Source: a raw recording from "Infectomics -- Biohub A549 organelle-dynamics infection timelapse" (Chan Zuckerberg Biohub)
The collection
Live A549 human lung adenocarcinoma cells carrying fluorescent reporters are imaged in 3D over time on Mantis, a combined label-free and light-sheet microscope, to follow organelle dynamics during flavivirus infection. With this marker there are 30 Zika virus fields (five wells) and 6 uninfected control fields (one well). Fields of one well can overlap, so they are not independent replicates.

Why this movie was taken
It is one of the Zika fields, MOI 5, and was not chosen for what it shows. Left panel, fluorescence: green is G3BP1, a cytosolic protein that gathers in stress granules; magenta is pAL17, a viral infection reporter. From general knowledge, not the record, such sensors are anchored in the endoplasmic reticulum and move into the nucleus once cut by the viral protease. Right panel: label-free phase of the same field, one plane. 55 frames, 30 min apart, 3 to 30 h after infection (taking the archive's 'hours post perturbation' as the first frame); 0.227 µm per pixel. Fluorescence is a projection that may not span the cells' whole depth, shown with gamma 0.7 and fixed contrast; the brightest parts can saturate. Bleaching, drift and focus are uncorrected.

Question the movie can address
Do the distributions of G3BP1 and the reporter, and the cells' shape and number, change over time, and in which cells?

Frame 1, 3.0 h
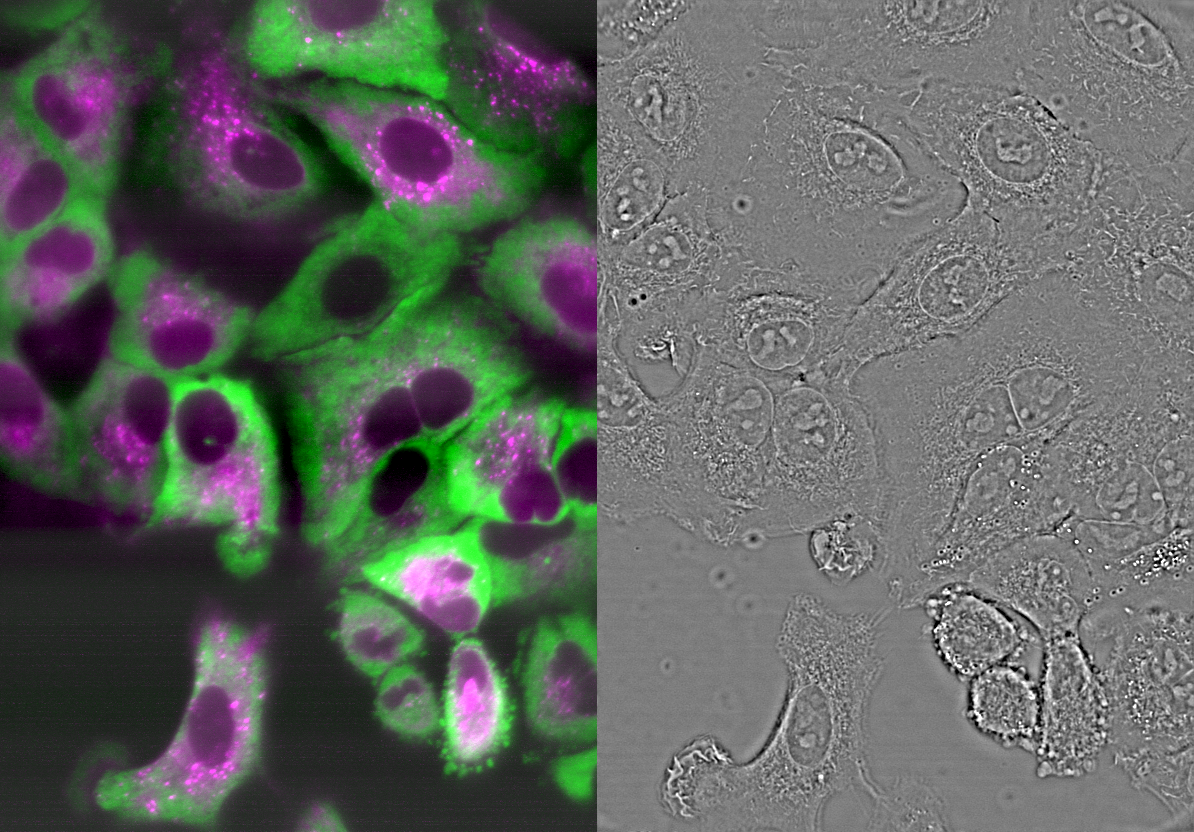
These are A549 lung epithelial cells in the first hours after Zika exposure, and most still look like a healthy, spread sheet bordering open space. From other work, Zika enters by endocytosis and its RNA is translated at the endoplasmic reticulum (ER), where the viral protease cuts the polyprotein and new genomes are copied. If pAL17 is the usual ER-anchored sensor, that protease would release it into the nucleus. G3BP1 reports the host side: it is normally dispersed, but condenses with stalled mRNAs into stress granules when translation initiation is blocked, a response Zika is known to dampen.

At 3 h, G3BP1 fills the cytoplasm smoothly and is excluded from nuclei, with no clear stress granules. pAL17 lies mainly in perinuclear haze and puncta, probably ER and vesicles. Many nuclei already carry weak signal, probably baseline, since little protease is expected this early; infection should therefore be judged by a rise within each cell. Expression of both reporters varies widely.

Nucleoli are crisp in the spread cells, and one large cell appears binucleate. Three compact cells with beaded edges stand apart; the smaller two could be recent daughters, or all three could be stressed or poorly attached. This frame cannot decide, nor show who is infected.

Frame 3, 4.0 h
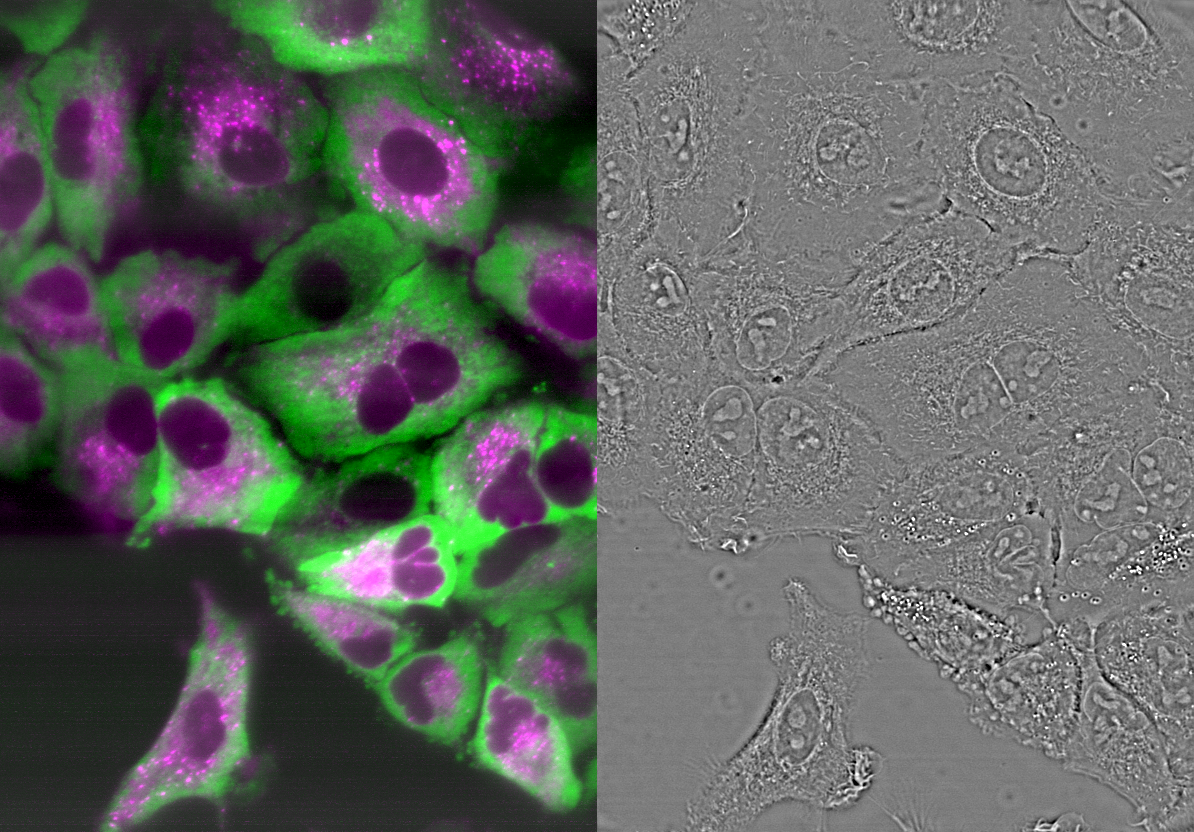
The cells are spreading and migrating, with no sign yet of a host or viral takeover. The three compact cells have flattened within an hour, which argues against them dying. In the smaller two, the small, irregular nuclei enlarged while pAL17 gathered beside them, leaving kidney-shaped nuclei. Sister cells rebuilding their nuclei and adhesions after mitosis would fit well, though the division itself was not seen. The third also flattened, revealing a deeply lobed nucleus; recovery from poor attachment remains possible for it.

Along the margin, the bright G3BP1 cell withdrew its ruffling tail and spread sideways toward the binucleate cell, and a gap within the sheet closed. The isolated cell moved its ruffles to another side and elongated, probably through actin-driven switching of its leading edge.

G3BP1 stays diffuse, without clear stress granules. pAL17 remains mostly perinuclear, even in the brightest cell with its lobed nucleus, and no nucleus shows a convincing rise, so protease activity is not yet detectable.

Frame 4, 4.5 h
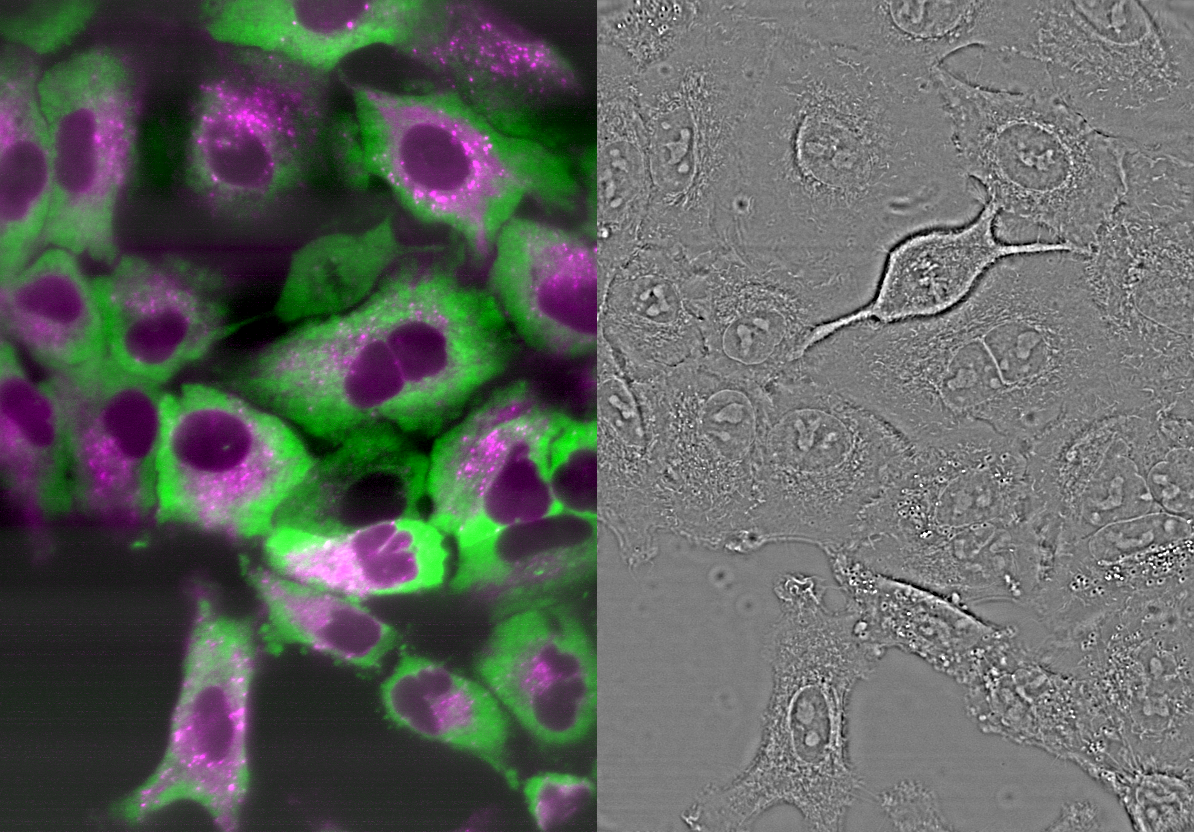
One cell in the sheet has entered mitosis, so at least this cell is still cycling after virus exposure. The sparsely pAL17-labelled cell above the binucleate one has lost its nuclear envelope: G3BP1, excluded from its round nucleus at 4.0 h, now enters that region except for a narrow central band, probably chromosomes aligned near metaphase. Its body has drawn in and thickened, leaving long tethers to neighbours. In other cells, mitotic rounding combines loosened adhesions with cortical tension, while retained attachments help guide the spindle. Its G3BP1 looks dimmer, but the projection may miss part of the thicker cell, so this need not be protein loss.

The isolated cell has shifted its ruffles to the end facing the sheet, another reversal of its leading edge. The compact cells at the margin are separating, the lowest having moved away.

No clear stress granules or nuclear pAL17 rise appear. Any daughters' nuclear signal should be judged only after their envelopes re-form.

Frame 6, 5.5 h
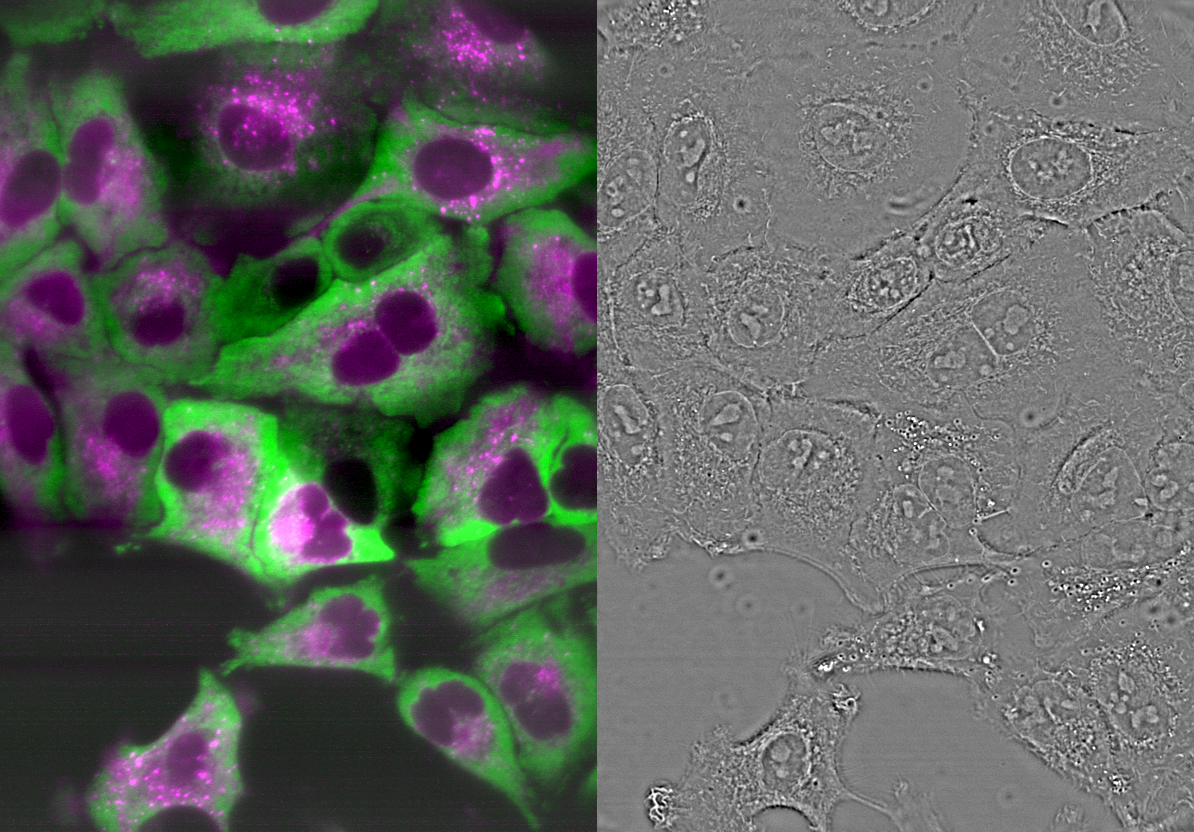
The mitotic cell has completed division, so virus exposure has not blocked its exit from mitosis by 5.5 h. Its metaphase confirms the earlier reading: chromosomes separated and two cells formed within half an hour, and by 5.5 h the daughters had flattened back into the sheet. Their small nuclei have enlarged and exclude G3BP1 again, showing that envelopes have re-formed and the chromatin is decondensing; the lumpy nuclear contrast in phase may be nucleoli rebuilding. Both nuclei are almost empty of pAL17, giving a low baseline for these weak expressors.

At the margin, the bright G3BP1 cell has pushed against its neighbour in the sheet. Its lobed nucleus has turned and pAL17 has gathered in the concavity, probably ER or Golgi-area membrane around the centrosome. The adjacent compact cell now shows a similar lobed nucleus. The isolated cell has shortened, pulling back from the sheet.

G3BP1 remains diffuse, and no nucleus gains pAL17 convincingly.

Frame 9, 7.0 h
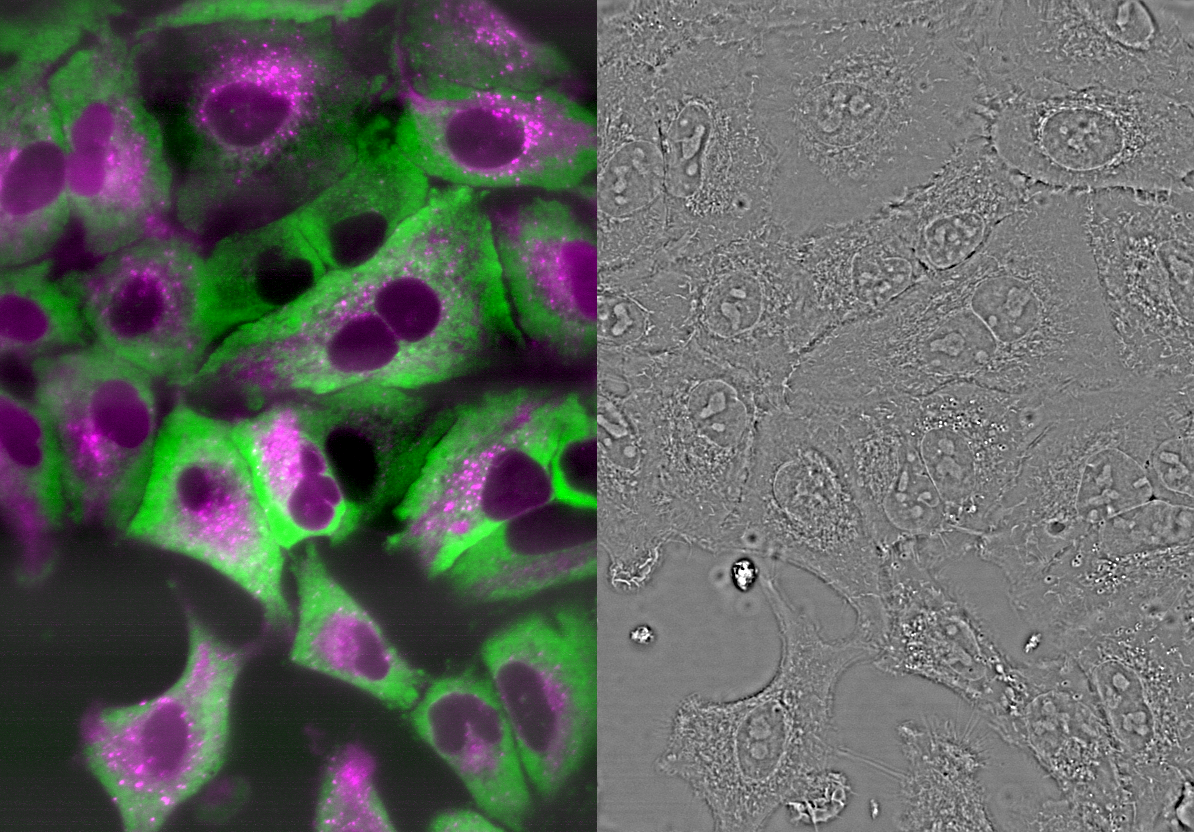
The margin cells are reconnecting with one another, while one cell in the upper left of the sheet gives the first sign that could be viral protease. Its elongated nucleus held about as much pAL17 as its surroundings up to 5.5 h, but is roughly 1.7 times brighter by 7.0 h and now stands out from its cytoplasm. Partial overlap with a neighbour makes this provisional.

The isolated cell reversed again: by 6.0 h it had sent a narrow arm toward the sheet, and by 7.0 h that arm had forked, one branch reaching the margin cells. Its concave edges suggest actomyosin tension between a few adhesions. The middle compact cell has stretched toward the bright G3BP1 pair while staying close to its lower neighbour. Another motile cell has entered from below.

The two daughters kept spreading along the binucleate cell, and their nuclei remain nearly free of pAL17, though such weak expressors could hide some cleavage.

In the left cell of the bright pair, the nucleus seems to shrink in fluorescence but stays a full oval in phase. Cytoplasm carrying pAL17 therefore probably overlies it, and this should not be read as nuclear entry. In its partner, the pAL17-rich membranes shifted to the far end of the lobed nucleus. G3BP1 remains diffuse, without clear stress granules.

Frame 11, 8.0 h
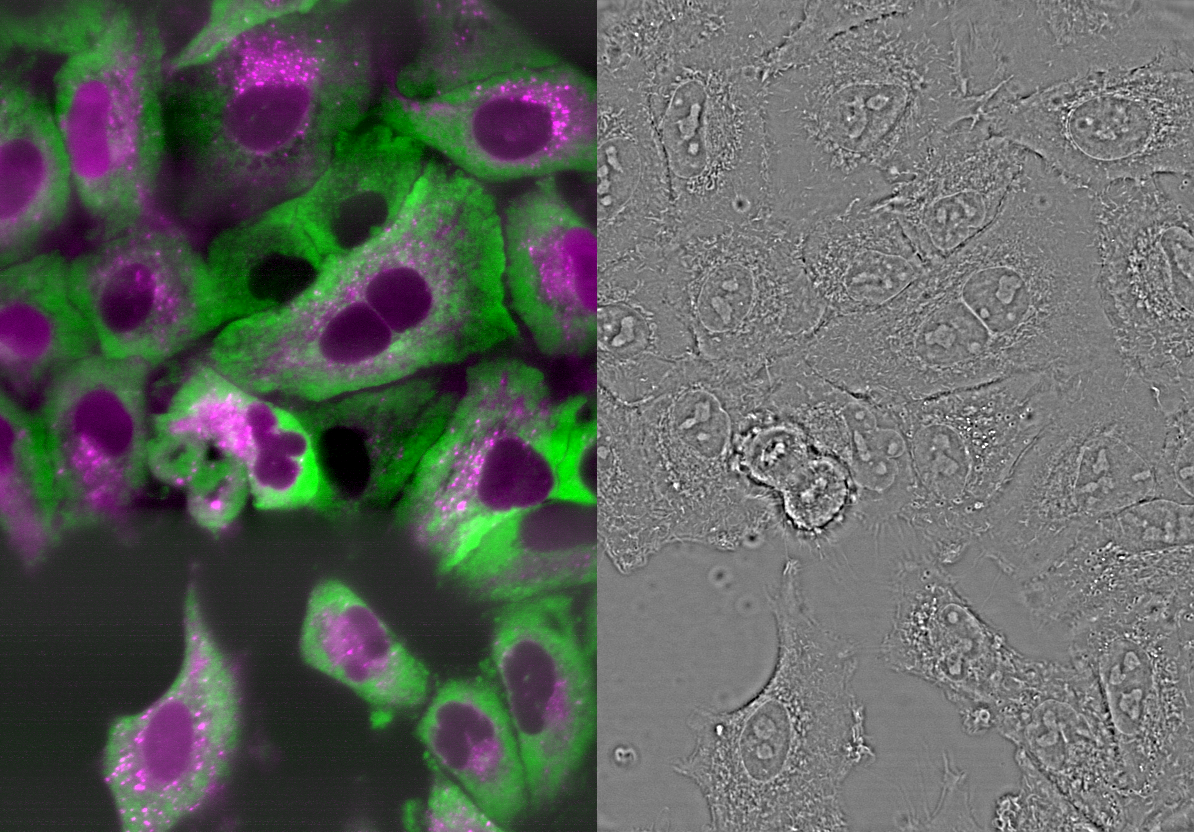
A second cell has divided, this time the left member of the bright G3BP1 pair. At 7.5 h its phase-visible nucleoli and nuclear outline had faded while G3BP1 was still largely kept out of the nucleus, which fits late prophase. By 8.0 h it is two rounded, refractile lobes joined at a waist, probably cytokinesis; blebbing death is less likely given two similar lobes, each with dense central material, probably chromosomes. The patchy pAL17 over the nucleus at 7.5 h probably reflects membranes rearranging around it rather than cleaved reporter. The daughters look dim in G3BP1, as the first mitotic cell did, and may partly rise out of the projection.

As the cell rounded, it withdrew its margin process and its contacts with the isolated and compact cells broke. Its lobed-nucleus partner, still adherent, spread pAL17-rich cytoplasm toward the vacated space.

Nuclear pAL17 is meanwhile rising in single non-dividing cells. The upper-left cell keeps brightening, and the cell at the field edge beside the binucleate cell has gained about half again since 5.5 h, while a cell at the left edge has just begun to rise. Protease release would fit. The first division's daughters and the binucleate cell stay flat, so this is not a field-wide signal change. No clear stress granules form.

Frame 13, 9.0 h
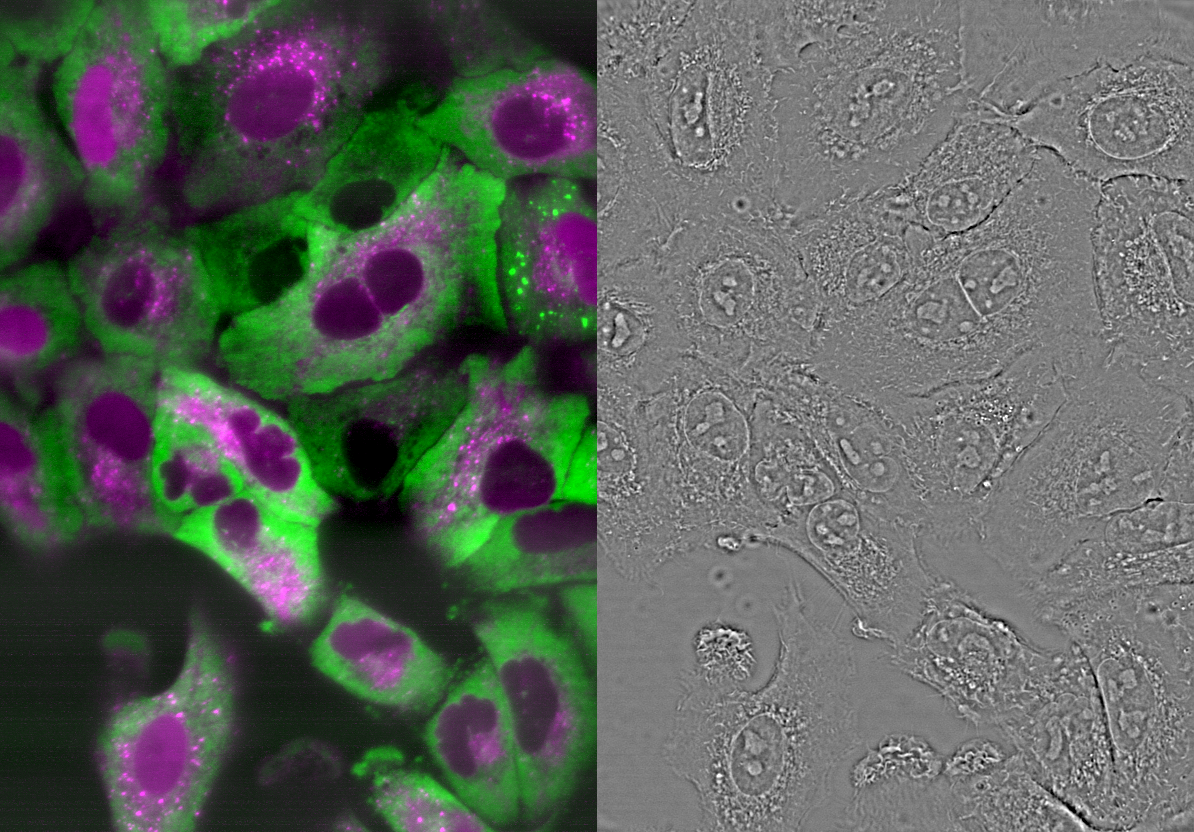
The first clear stress granules have formed, in the cell at the edge of the field beside the binucleate cell. Its G3BP1 was smooth at 8.5 h; by 9.0 h it sits in discrete, often large and irregular cytoplasmic foci and the diffuse pool between them is dimmer, as expected if existing protein condensed with stalled mRNAs. Viral double-stranded RNA activating the kinase PKR, which shuts down translation initiation, is a plausible cause, but another stress could do the same. This cell's nuclear pAL17 had climbed about 1.5-fold between 5.5 and 8.0 h and then levelled off, so the reporter rose before the granules, the order expected if protease accumulated before the RNA was sensed. Neighbours remain diffuse, pointing to a trigger within this cell.

The upper-left cell, whose nucleus has been brightening since about 6.5 h, still has smooth G3BP1. The isolated cell's nucleus has begun to brighten too.

The second division is confirmed: by 8.5 h both daughters had flattened, rebuilt nuclei and regained bright G3BP1, so their earlier dimness was not lasting protein loss. The lower daughter reaches toward the compact cells. The upper one's nucleus is lobed around pAL17-rich membrane, suggesting such lobing can arise as nuclei reassemble after mitosis.

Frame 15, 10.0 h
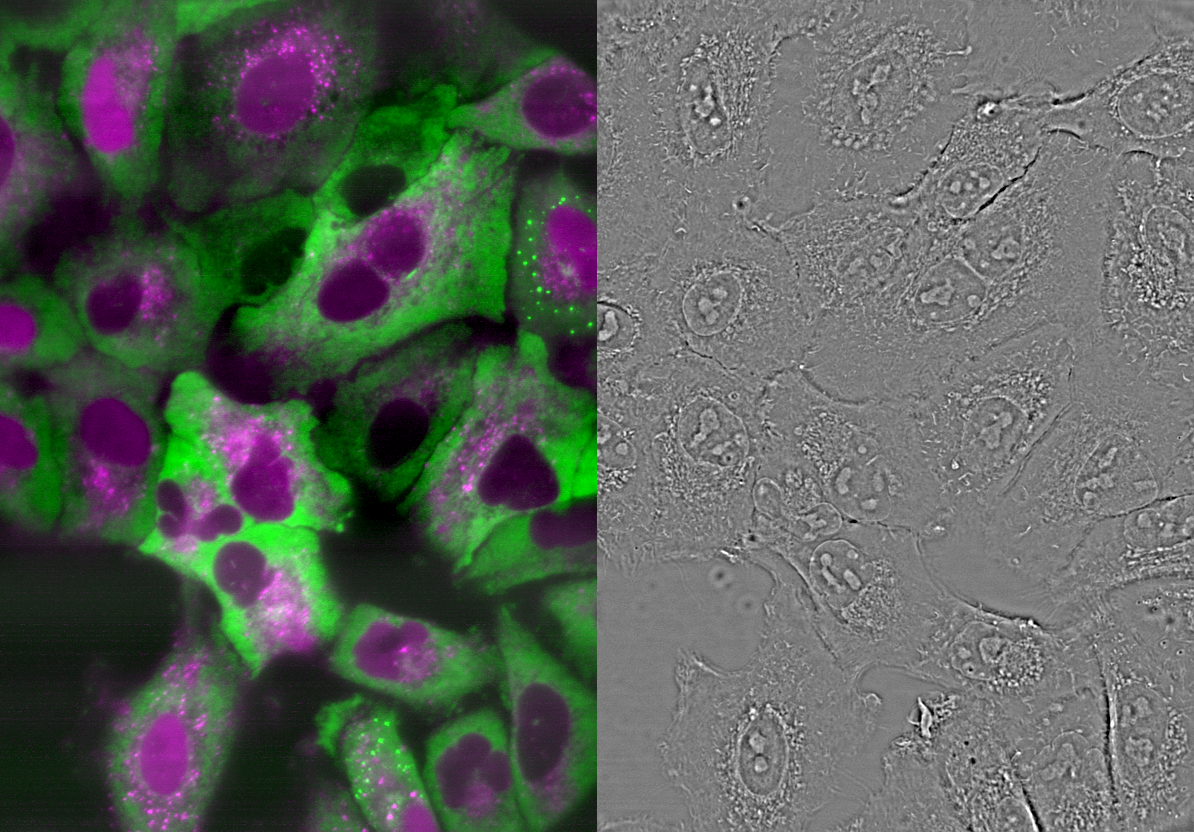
A second cell has now formed stress granules: the motile cell that entered along the lower edge. Its cytoplasm had no clear foci at 9.5 h, but by 10.0 h bright G3BP1 puncta are scattered through it, so assembly took at most about half an hour. It lies far from the first granule-bearing cell, and the cells between them stay diffuse. That fits independent, cell-by-cell triggering, perhaps as viral RNA is sensed, rather than a stress shared by the whole field. Its nucleus is only partly in the field, so its bright pAL17 cannot be called a rise.

In the first cell, large, irregular bodies gave way between 9.5 and 10.0 h to fewer, small, round dots. Partial disassembly is possible. In other work on A549 cells, activated RNase L shrinks stress granules and leaves small round G3BP1 bodies of a different kind (PMC7008361), which would fit this switch; G3BP1 alone cannot tell them apart, and translation is not shown to have recovered.

Nuclear pAL17 keeps rising in the upper-left cell, the isolated cell and the left-edge cell, the last having doubled since 7 h, all with smooth G3BP1 so far. The lower daughter of the second division has broadened, and the isolated cell's process now reaches it. Its sister's nucleus remains deeply lobed.

